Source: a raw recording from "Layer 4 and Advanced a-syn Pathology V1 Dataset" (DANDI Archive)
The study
Alpha-synuclein preformed fibrils, which seed Lewy-like aggregates, were injected into mouse primary visual cortex (V1). Neuronal calcium was then imaged in vivo, in layer 4 at 3-6 months after injection and, in another mouse line, at a later stage (11-13 months).

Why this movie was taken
It is one of many runs, with or without visual stimulation, collected to follow V1 activity. This is a spontaneous run in a live Scnn1a-Cre:GCaMP8s mouse, 3 months after injection; the file does not say whether it received fibrils or was a control. Two-photon imaging; GCaMP8s, mainly in layer 4 excitatory neurons, brightens when they fire and does not label aggregates. Left: fluorescence, fixed contrast. Right: same field, rise above each pixel's 30th percentile in this clip (dF/F), black 0% to white +100%; fine speckle is noise, embossed edges are tissue motion. The clip covers 0-59.6 s (clip time), 150 frames about 0.4 s apart, each averaging 4 raw frames (10 Hz), from raw frames 374-973 of 3000. Averaging blurs fast events. Frames were rigidly aligned (largest shift 3 px) and smoothed; bleaching was not corrected. Scale not recorded; the picture may be rotated or mirrored.

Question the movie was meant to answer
What spontaneous calcium activity, if any, do the labelled V1 neurons show, in which cells and when?

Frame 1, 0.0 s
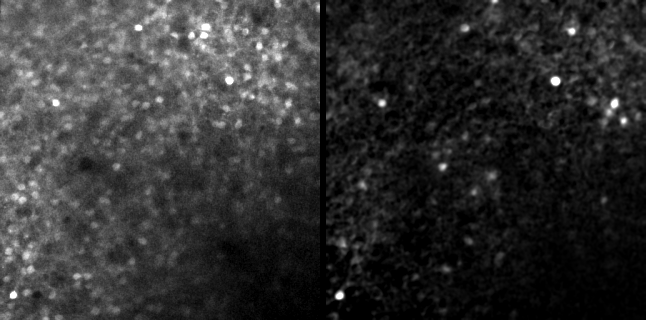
Layer 4 excitatory neurons of V1 are the main cortical recipients of visual input from the thalamus. They excite one another, are restrained by local interneurons, and pass activity on to layer 2/3. Without a visual stimulus they still fire, driven by ongoing thalamic and recurrent input and by the animal's arousal state. When a neuron spikes, calcium enters through voltage-gated channels and binds GCaMP8s, so its soma brightens quickly and fades as calcium is cleared. The study asks whether seeded alpha-synuclein pathology, which can disturb synapses, alters this activity. This mouse's treatment is unknown and aggregates are unlabelled, so the run can show only activity.

At this moment the network is sparsely active. Of the many labelled somata, only a handful stand well above their own baseline: a few isolated cells far apart, plus a small group of neighbours whose joint rise may reflect shared input, though one frame cannot establish that. A cluster of cells bright in raw fluorescence shows little dF/F, so their brightness is probably high resting signal, from strong expression or raised calcium, rather than a current rise. The dim region probably reflects weaker expression or overlying vessels, so silence there is harder to interpret.

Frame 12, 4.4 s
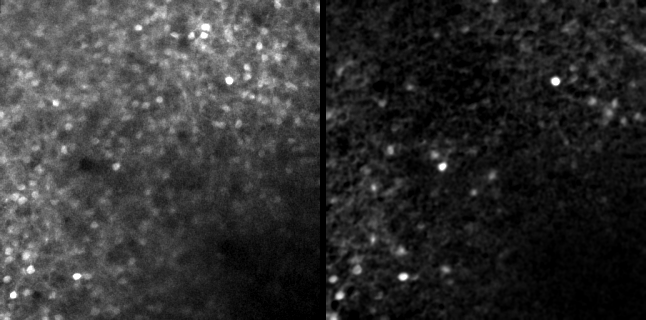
Activity passes from one sparse set of layer 4 neurons to another rather than sweeping the whole population. Of two isolated, initially active somata, one fades within the first second, while the other dips by 0.8 s, rebounds several times until about 2.4 s and only then fades. The small neighbouring group stays raised until about 2.4 s, then dims. The group's similar time course modestly supports shared input, but does not prove it. Meanwhile, a neuron across the field switches on between 0.8 and 1.6 s, dips, then climbs again by 3.6 s, and a central neuron falls and recovers twice. These re-rises probably reflect separate spike bursts, as recurrent and thalamic drive repeatedly brings each cell to threshold. A small soma in the dim region is weakly raised at 1.2-1.6 s, so cells there are not all silent.

One neuron stays at the top of the dF/F scale throughout. GCaMP8s normally fades within about a second after spikes, so this cell is probably firing repeatedly, though chronically raised calcium is possible and the display cap hides finer fluctuations. A few weaker rises near the newly active neuron do not establish a local ensemble.

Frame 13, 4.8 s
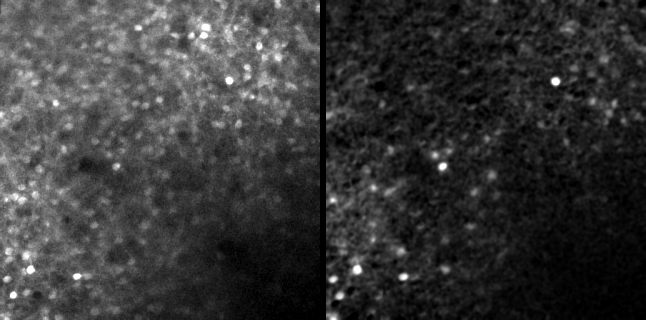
One layer 4 neuron now fires strongly as a small, widespread rise begins around it. Its soma, about half-way up the dF/F scale at 4.4 s, reaches nearly the top by 4.8 s and also brightens in raw fluorescence, so this is a real calcium rise, not noise. A jump this large within one averaged frame fits a short burst of spikes, because GCaMP8s rises within milliseconds of spikes in cortical neurons (PMC10060165). The burst probably adds to calcium left from earlier firing, but spike number and exact onset are lost in the averaging.

A smaller soma farther along the same side of the field also jumps, and about a dozen others rise more weakly. The strongly active central neuron and the persistently bright one stay high, and no strongly active cell clearly fades. Neuropil brightens by about 3-5% in every part of the labelled field without measurable sideways tissue movement, so a brief common increase in axonal and dendritic drive is plausible, although a slight focus change cannot be excluded. Faint rises beside the central neuron are too weak to show that it recruits its neighbours.

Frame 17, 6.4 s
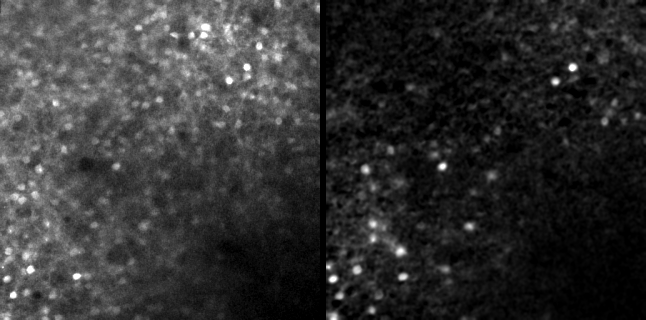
Local subsets of layer 4 neurons now become active together while other cells begin to quieten. Three neighbouring somata, already moderately raised at 4.8-5.2 s, are all strong from 5.6 to 6.4 s, but by different routes: one jumps at 5.6 s, one steps up between 5.2 and 6.0 s and the third climbs gradually. Diffuse signal between them rises too, probably from active dendrites and axons or out-of-focus cells. This overlap fits shared thalamic or recurrent input, but 0.4 s sampling cannot show which cell led, and one co-activation does not establish an ensemble. An isolated soma farther off also rises at 5.6 s, and another follows at 6.0 s. The number of clearly active cells reaches its highest so far at 5.6 s.

Elsewhere, a neuron that jumps to about three-quarters of the dF/F scale at 5.2 s reaches the cap at 5.6 s, brightening in raw fluorescence as well, which fits a spike burst. Its already active neighbour begins to fade by 6.4 s, as does the neuron that burst at 4.8 s, so calcium clearance now outpaces entry there. The central neuron stays high, probably through continued firing. These opposite changes argue against a single field-wide wave.

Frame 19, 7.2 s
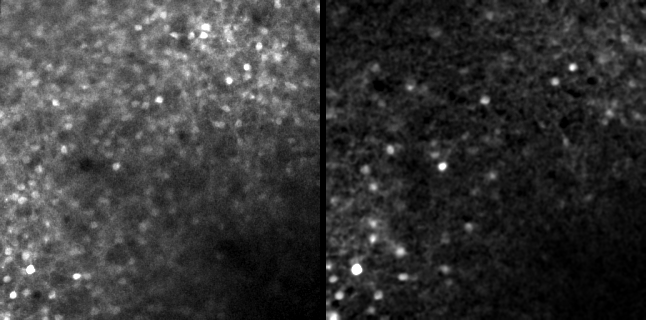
A few layer 4 neurons start or renew their firing while other strong cells begin to fade. The largest change is a fresh rise in the soma on the densely active side that burst at 4.8 s: after dipping to about 80% of the dF/F scale at 6.4 s, it is back at the cap by 6.8 s and stays there at 7.2 s. This fits renewed, probably prolonged spiking, though the display cap hides its later course. A distant neuron climbs in two steps over the same interval, probably as successive spikes add calcium before the last is cleared, and a third cell strengthens more modestly.

The three neighbouring somata stay strong and diverge only slightly: two lose a little signal, while the third briefly strengthens at 6.8 s. Their earlier overlap is therefore not matched by a clear joint decline. Two other bright neighbours also fade, mostly after 6.8 s. The central neuron stays high, and a faint thin line near it at 7.2 s may be an active dendrite, but cannot be assigned to it. Slightly brighter neuropil could be weak diffuse activity or a small focus change.

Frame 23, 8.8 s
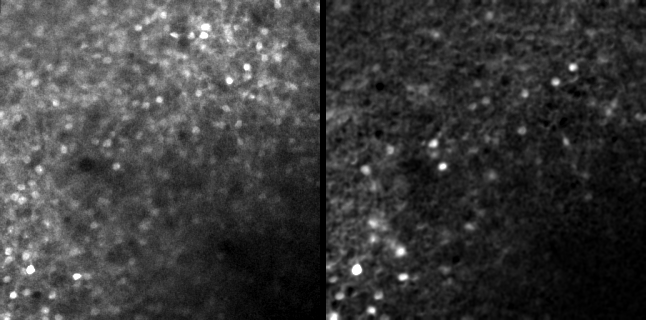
Several layer 4 neurons begin or strengthen their firing almost together near the end of this interval. The clearest is a close neighbour of the central neuron: weak at 8.0 s, slightly raised at 8.4 s, then strongly raised at 8.8 s in both dF/F and raw fluorescence, which fits a spike burst. The central neuron was already high throughout, so it may contribute excitation, but its steady signal gives no sign that it triggered the burst. Scattered somata, including some across the field and some on the densely active side, also rise at 8.8 s. This probably reflects a brief increase in common drive, although the slightly brighter, textured neuropil could include tissue motion.

Elsewhere, one isolated neuron fades stepwise and another falls after 8.0 s, as calcium clearance outpaces entry. Two of the three clustered neighbours on the densely active side strengthen again around 8.0 s, with diffuse signal between them, while the third fades until 8.4 s and recovers at 8.8 s, so even close neighbours with overlapping activity do not fire in step. The strongest soma there stays high, probably through repeated firing.

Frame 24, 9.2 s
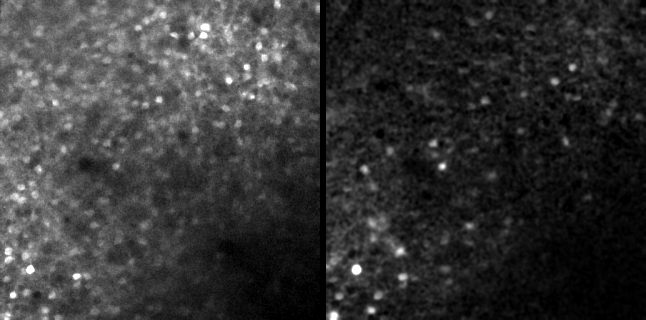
The brief, widespread rise at 8.8 s is already subsiding, and layer 4 activity becomes sparser again. The central neuron's close neighbour loses about a third of its signal in one frame, in both dF/F and raw fluorescence, and several scattered somata that had just risen also dim. For a fast indicator such as GCaMP8s, this fits short bursts followed by calcium clearance.

Neuropil between the somata dims by 2-5% over most of the labelled field at the same time, but hardly at all on the densely active side. Diffuse input to axons and dendrites may have fallen, although the raw field is also crisper now and the fading neighbour has a dark patch along one side, so slight tissue motion or a small focus shift probably contributes.

The central neuron dims only a little, and the strongest soma on the densely active side stays at the top of the scale, so both probably keep firing while weaker cells fall quiet. No new strong onset stands out.

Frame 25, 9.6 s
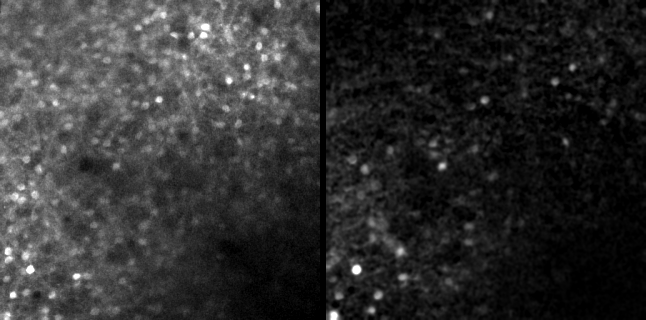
Layer 4 keeps settling, with calcium clearance outpacing entry in most of the recently active neurons and no strong new burst. The central neuron now dims more clearly than at 9.2 s, so its long run of firing has probably slowed, and its close neighbour fades further, as expected after a short burst. Two nearby active somata across the field decline modestly together, as do several cells on the densely active side, but fading after earlier activity needs no shared signal to explain it.

Against this trend, one isolated soma near that pair holds or slightly strengthens, and the strongest cell on the densely active side stays at the top of the scale, so firing probably persists in a few cells. Faint rises elsewhere are too weak to call spike bursts. Neuropil over the far side of the field dims again while fine processes look sharper in raw fluorescence, so a small focus shift may contribute to the apparent quieting.

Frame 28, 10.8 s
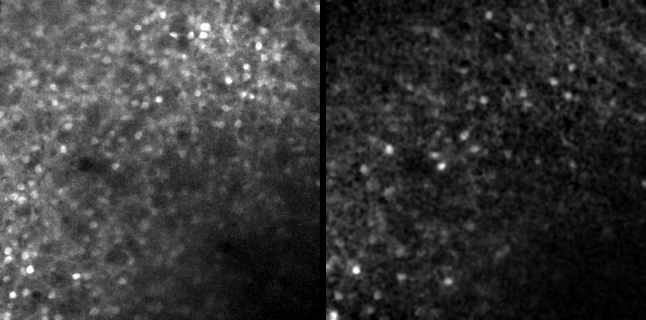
A new set of layer 4 neurons begins firing, ending the settling seen at 9.6 s. In the middle of the field, one soma, modest at 9.6 s, climbs stepwise to a strong signal by 10.8 s and brightens in raw fluorescence, which fits successive spikes adding calcium faster than it is cleared. Nearby, a second soma emerges at 10.0 s and strengthens by 10.4 s, as an already active cell brightens again. Their overlapping rises suggest shared or recurrent input, but their different time courses do not show one cell recruiting another. Weaker onsets appear in scattered cells farther away.

The strongest soma on the densely active side stays at the top of the scale throughout, with only a slight loss at its rim by 10.8 s, while its clustered neighbours fade, so its firing is not tied to theirs. By 10.8 s neuropil is brighter across much of the field. The tissue barely moves sideways in that step, so diffuse axonal and dendritic activity is plausible, though a small focus change may contribute.

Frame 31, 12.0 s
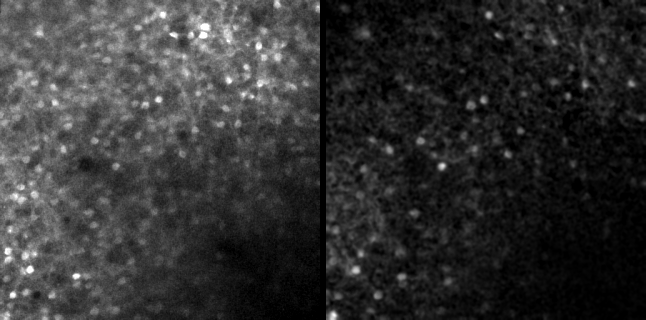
Firing keeps passing between individual layer 4 neurons rather than building into a population event. The sharpest onset is a close neighbour of the strongest soma on the densely active side: near baseline at 10.4 s, it reaches about 85% dF/F by 11.2 s and is down to about half by 12.0 s, as expected when a short spike burst ends and calcium is cleared. The strongest soma beside it finally falls clearly below the cap by 12.0 s, so its long firing has probably slowed.

Across the field, a moderately raised soma brightens at 11.2 s and fades over the next two frames, while its own close neighbour emerges at 11.6 s and stays up at 12.0 s. This sequence could reflect excitation from the first cell, but staggered responses to shared input or independent firing explain it equally well.

Another soma, closer to the steadily bright mid-field neuron, switches on at 11.6 s as a ring, because GCaMP8s is largely excluded from the nucleus. That mid-field neuron stays high, probably through continued spiking, while two cells near it fade. Neuropil dims overall from its 10.8 s level, through weaker diffuse activity or a focus shift.

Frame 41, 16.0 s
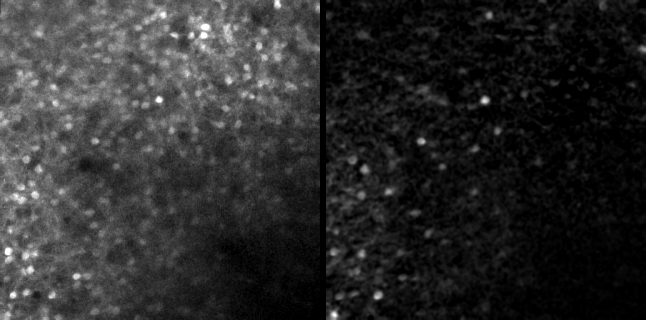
Layer 4 activity stays sparse, and the neurons carrying it change again. In a close pair of raised somata, one jumps to the top of the dF/F scale by 12.8 s and brightens in raw fluorescence, while its partner fades slightly. The stronger cell weakens by 14.8 s, climbs to a second peak at 15.6 s and is already falling at 16.0 s, so it probably fires at least two spike bursts. The partner recovers only modestly around 14.0 s and fades through the second burst, so proximity does not lock their firing together.

The steadily bright mid-field neuron declines from about 12.8 s, recovers partly at 14.8 s and has lost more than half its signal by 16.0 s, so its sustained firing probably tapers rather than stopping at once. The neighbour that switched on at 11.6 s instead holds at about 60% dF/F from 12.8 s, with a shallow dip around 15 s.

At 14.0 s, an isolated neuron near the densely active side peaks while several dim somata between that side and the dark region appear together, then mostly fade. This could be brief shared input or a focus shift. Neuropil falls by 16.0 s, but streaked texture suggests motion, so reduced diffuse activity is uncertain.

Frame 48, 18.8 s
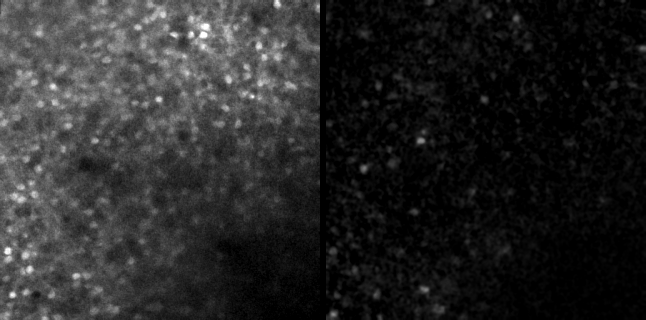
Layer 4 falls towards a quieter state, as calcium clearance outpaces entry in most active neurons, but firing does not stop. One of the strongest somata at 16.0 s loses about a third of its signal by 16.8 s and nearly two-thirds by 18.0 s, then stays weakly raised, which fits firing that ends or tapers. Another on the densely active side fades by 17.6 s. The bright soma at that side's far edge holds until about 17.6 s and has halved by 18.8 s.

Two cells run against this trend. One dims until 16.8 s, is strongly raised by 17.6 s and then decays, probably after a renewed spike burst. The other dips at 16.8 s and recovers by 17.6 s, but stays raised longer. Its immediate neighbour appears at 16.4 s and is weak again by 17.6 s, so their brief overlap does not show lasting coupling. Near the densely active edge, a further soma strengthens late, around 18.4-18.8 s.

Neuropil drops abruptly at 18.8 s, by about 4-6%. Diffuse activity may have fallen, but the tissue steps sideways at 17.6-18.8 s, with embossed texture and then a crisper raw field, so motion or refocusing may exaggerate the quieting.

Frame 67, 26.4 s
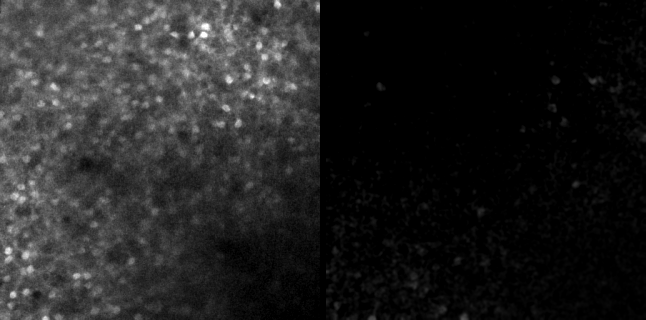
Layer 4 firing recovers partly from the lull at 18.8 s, then fades to the quietest state so far. One soma on the side away from the persistently bright cluster peaks at 20.0 s at about 60% dF/F and is nearly quiet by 22.4 s, as expected after a burst, while a neighbour peaks briefly at 20.4 s. The strongest onsets follow at 22.0 s, when two widely separated somata, one mid-field and one beyond the bright cluster, jump in the same averaged frame, as in spike bursts; another cell near the cluster peaks at 23.2 s. The first two then decline over about three seconds, so some spiking probably continued. One input could reach both cells, but a single coincidence does not prove it. A weakly raised soma at the dark region persists to about 25.2 s.

Neuropil rises at 22.0 s, dips at 22.8 s and is raised again at 24.0-24.8 s; the tissue moves repeatedly at 19.6-22.8 s, so only the later rise is free of clear motion. At 25.6 s the neuron that stayed at the cap early in the run rises alone and has largely faded within 0.8 s, so its calcium can clear quickly.

By 26.4 s nearly all cells have dimmed and neuropil is at its lowest so far. Reduced arousal or thalamic drive could withdraw such activity, but a focus shift may account for part of the drop.

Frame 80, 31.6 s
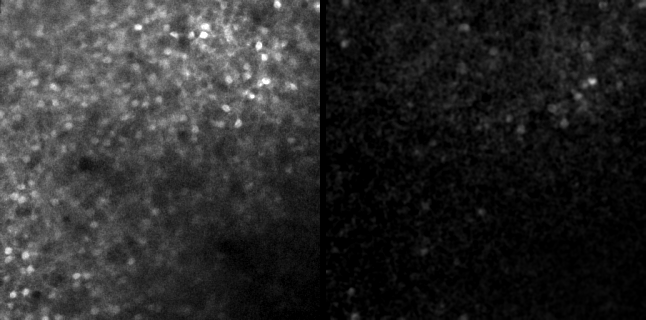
The quiet state at 26.4 s is brief. Layer 4 firing resumes within 0.8 s, but mostly in two small patches. Near the persistently bright cluster, two separate somata brighten strongly by 27.2 s in both dF/F and raw fluorescence, which fits spike bursts. One is quiet again by 28.0 s; the other stays high, then fades by 28.8-30.0 s. Three nearby cells are raised with it at 28.0 s, while a few somata at the far corner rise and decline over similar times. Common drive could link the two patches, though embossed texture at 28.0 s means motion may inflate weak rises.

Most then wind down, but one of the three stays raised through 30.8 s and strengthens at 31.6 s, probably through renewed spiking, as a weakly active neighbour also brightens. Neuropil rises around them and across that more strongly labelled half of the field, so diffuse axonal and dendritic activity may be returning there, although one frame cannot exclude a focus shift.

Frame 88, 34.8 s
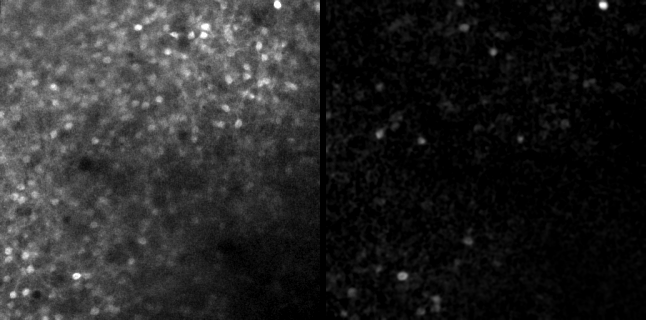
Layer 4's local resurgence lasts only about two seconds before firing shifts to scattered cells. Near the persistently bright cluster, the pair rising at 31.6 s and a soma beyond it are strong at 32.0 s. By 32.8 s the pair has faded as an adjacent neuron peaks in both dF/F and raw fluorescence; that neuron stays high until 33.6 s and is nearly quiet at 34.4 s. This succession could reflect local recurrent excitation, but staggered responses to shared input fit equally well.

One soma at the field edge brightens sharply at 32.0 s and remains at the top of the dF/F scale through 34.8 s, well after the embossed motion texture has gone, so it is probably firing repeatedly. Two separate somata emerge from 33.2 s and last longer than their neighbours, while a distant cell jumps at 34.8 s, as in a spike burst. Neuropil falls after 32.0 s, so the possible return of diffuse activity at 31.6 s was not sustained, and motion probably inflated its 32.0 s peak.

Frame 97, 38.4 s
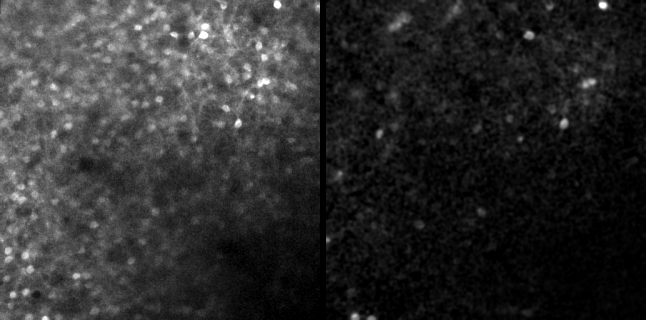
Layer 4 sinks to another low around 36.0 s, then recovers through cells in several places. As neuropil drops to its lowest so far, one soma that had jumped to the top of the dF/F scale at 35.2 s stays strongly raised, so some firing outlasts the fall in diffuse signal. It remains moderately raised through 38.4 s. The cell that jumped at 34.8 s loses about two-thirds of its signal between 34.8 and 35.6 s, as after a short burst. The edge neuron dips at 36.0 s and is back near the cap by 36.8 s, so it is probably firing in repeated bursts rather than at a fixed rate.

Recovery starts in a far-corner soma, which climbs from 36.4 s and peaks near 80% dF/F at 37.6 s, and in one bordering the dark region, which climbs over about a second to a plateau at 37.2 s, also brightening in raw fluorescence. Both fit accumulating spikes. Two adjoining somata near the second cell follow from 37.2-37.6 s and strengthen by 38.4 s, when a cell in the persistently bright cluster is also raised. This order could reflect returning common drive as easily as recruitment. Neuropil rises by 2-7% too, with little sideways motion, but newly visible fine processes and elongated patches mean a focus shift may contribute.

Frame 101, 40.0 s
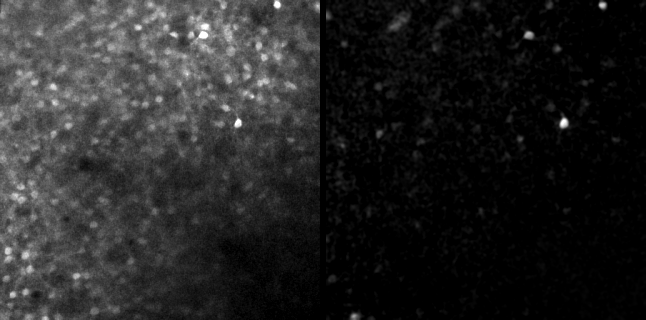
The recovery seen at 38.4 s does not spread: layer 4 firing narrows to a few strong neurons as most others wind down. The soma bordering the dark region leaves its plateau and climbs to near the top of the dF/F scale by 38.8-39.2 s, then stays there, brightening in raw fluorescence too, so it probably fires faster or in repeated bursts. A short process extends from it, most likely a proximal dendrite sharing the calcium rise.

The adjoining pair fades together from 38.8 s and is almost gone by 40.0 s. Their decline while this cell strengthens weakens the idea that it was driving them; shared input that has since been withdrawn fits better. The neuron in the persistently bright cluster dips at 38.8 s and recovers by 39.6 s, probably through renewed spiking, as a small soma nearby rises modestly.

Neuropil falls sharply at 40.0 s, but fine processes look crisper, so a focus shift may exaggerate any loss of diffuse activity.

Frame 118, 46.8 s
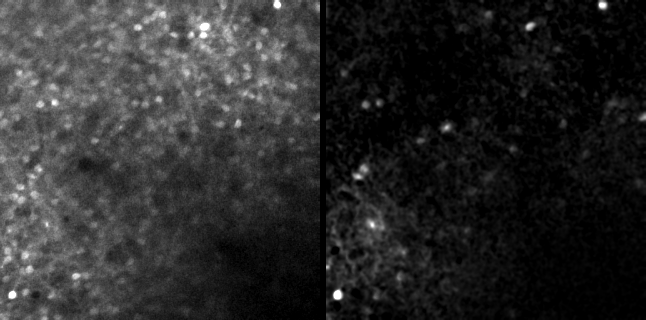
Layer 4 stays in a low from about 40.4 to 45.6 s, broken only by a few cells, then firing resumes in several places at once. The strong neuron bordering the dark region holds near the top of the dF/F scale until 41.2 s, drops to about two-thirds, partly recovers at 43.2 s and fades through 46.8 s, so its repeated firing tapers. Two scattered cells rise together at 41.2 s and largely subside within about a second, as in short bursts. The bright-cluster neuron also winds down by 44.4 s, with a brief rebound near 42.4 s; at 46.8 s its immediate neighbour is raised instead, so these adjoining cells do not fire as a unit.

Recovery begins by 44.8 s, when an edge neuron beyond the cluster strengthens; two small pairs of somata appear faintly by 45.6 s. At 46.0 s a soma at the opposite corner jumps to the cap, also brightening in raw fluorescence, as in a strong burst; this cell was already active at the start of the run. By 46.8 s both pairs are clearer. Neuropil rises mainly around that corner, which fits regional drive to axons and dendrites. However, the tissue shifts at 46.0-46.4 s and some resting-bright somata there now appear as dark holes, so motion or a focus shift probably contributes.

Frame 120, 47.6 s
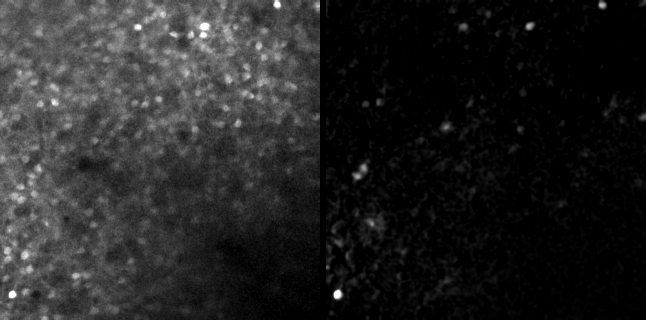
The regional surge at 46.8 s collapses within 0.8 s, but a few layer 4 neurons outlast it. Neuropil around the active corner drops by 47.2 s and again by 47.6 s, and a compact bright spot there, with a diffuse halo that may be an out-of-focus cell or active processes, fades with it. Diffuse drive may have been withdrawn, but curved, embossed edges replace the dark holes near that corner, so tissue motion still distorts the signal and probably inflated the earlier peak.

The corner soma stays at the cap, probably through continued spiking, while the edge neuron beyond the bright cluster, also near the cap at 46.8 s, loses about a third of its signal. The two small pairs recovering at 46.8 s now diverge: the more widely spaced one fades by 47.2 s, while the touching one dims more slowly. A mid-field soma also fades, as calcium clearance outpaces entry. On the bright-cluster side, one soma emerges by 47.2 s and stays raised, brightening in raw fluorescence too, which fits new spiking as the diffuse signal falls. The cluster neuron raised at 46.8 s persists nearby.

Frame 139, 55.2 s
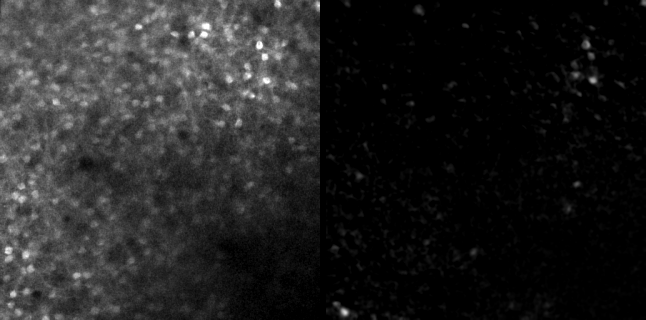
Layer 4 firing shifts from the earlier active corner to a patch of neurons beyond the bright cluster, across a near-quiet gap. The corner soma stays near the cap until 48.4 s, then fades over several seconds and is almost gone by 52.8 s, and the touching pair fades too, so the drive there has probably ended. The soma beside the bright cluster that emerged at 47.2 s peaks at 48.0-48.4 s, as in a spike burst, and declines more slowly.

In the new patch, two close somata rise at 50.4 s and peak at 50.8 s. By 52.8 s they have faded and two others nearby are raised, one near the cap. At 53.2-54.0 s neuropil is the lowest of the run so far, though tissue movement nearby in time may exaggerate this, and the strongest soma alone remains clear. By 55.2 s its partner and several neighbours are raised with it. Repeated shared or recurrent input would explain this local clustering, but the order does not show recruitment. A far-corner soma also climbs steeply from 54.4 to 55.2 s.

The dim-region soma that was weakly raised at 22-25 s reappears from 49.2 s and stays raised until about 52.4 s. The widespread textured rise at 50.0 s coincides with a tissue shift and a blurrier raw field, so it is probably motion rather than population firing.

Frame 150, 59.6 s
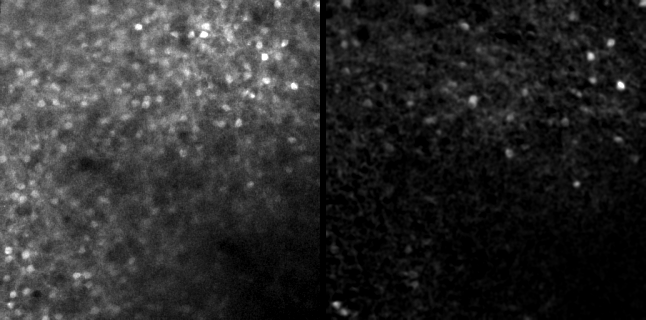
Layer 4 firing first concentrates in the patch beyond the bright cluster, then disperses to other cells. Two close somata there outlast their neighbours at 56.0-56.8 s and reach or approach the cap by 57.6 s, brightening in raw fluorescence, which fits repeated spiking. Several neighbours and the diffuse signal between them rise again at 57.6 s, so shared or recurrent drive probably returned. By 59.6 s both somata have faded, the lower-signal one more, while a nearby edge neuron jumps to the cap with clear raw brightening, as in a strong burst. Three scattered somata also rise, two of them toward mid-field.

Two adjoining far-corner neurons stay raised until about 58.8 s, then dim. The dim-region soma dips around 57.6 s and recovers, confirming weak, intermittent activity there. Neuropil rises by about 4-9% across the labelled field in the last frame. The tissue does not measurably shift sideways in that step, so wider common drive to axons and dendrites is plausible, but a few dark holes leave a focus change possible, and one frame cannot show whether the rise lasts. The clip ends with sparse, shifting firing and no established population-wide event.

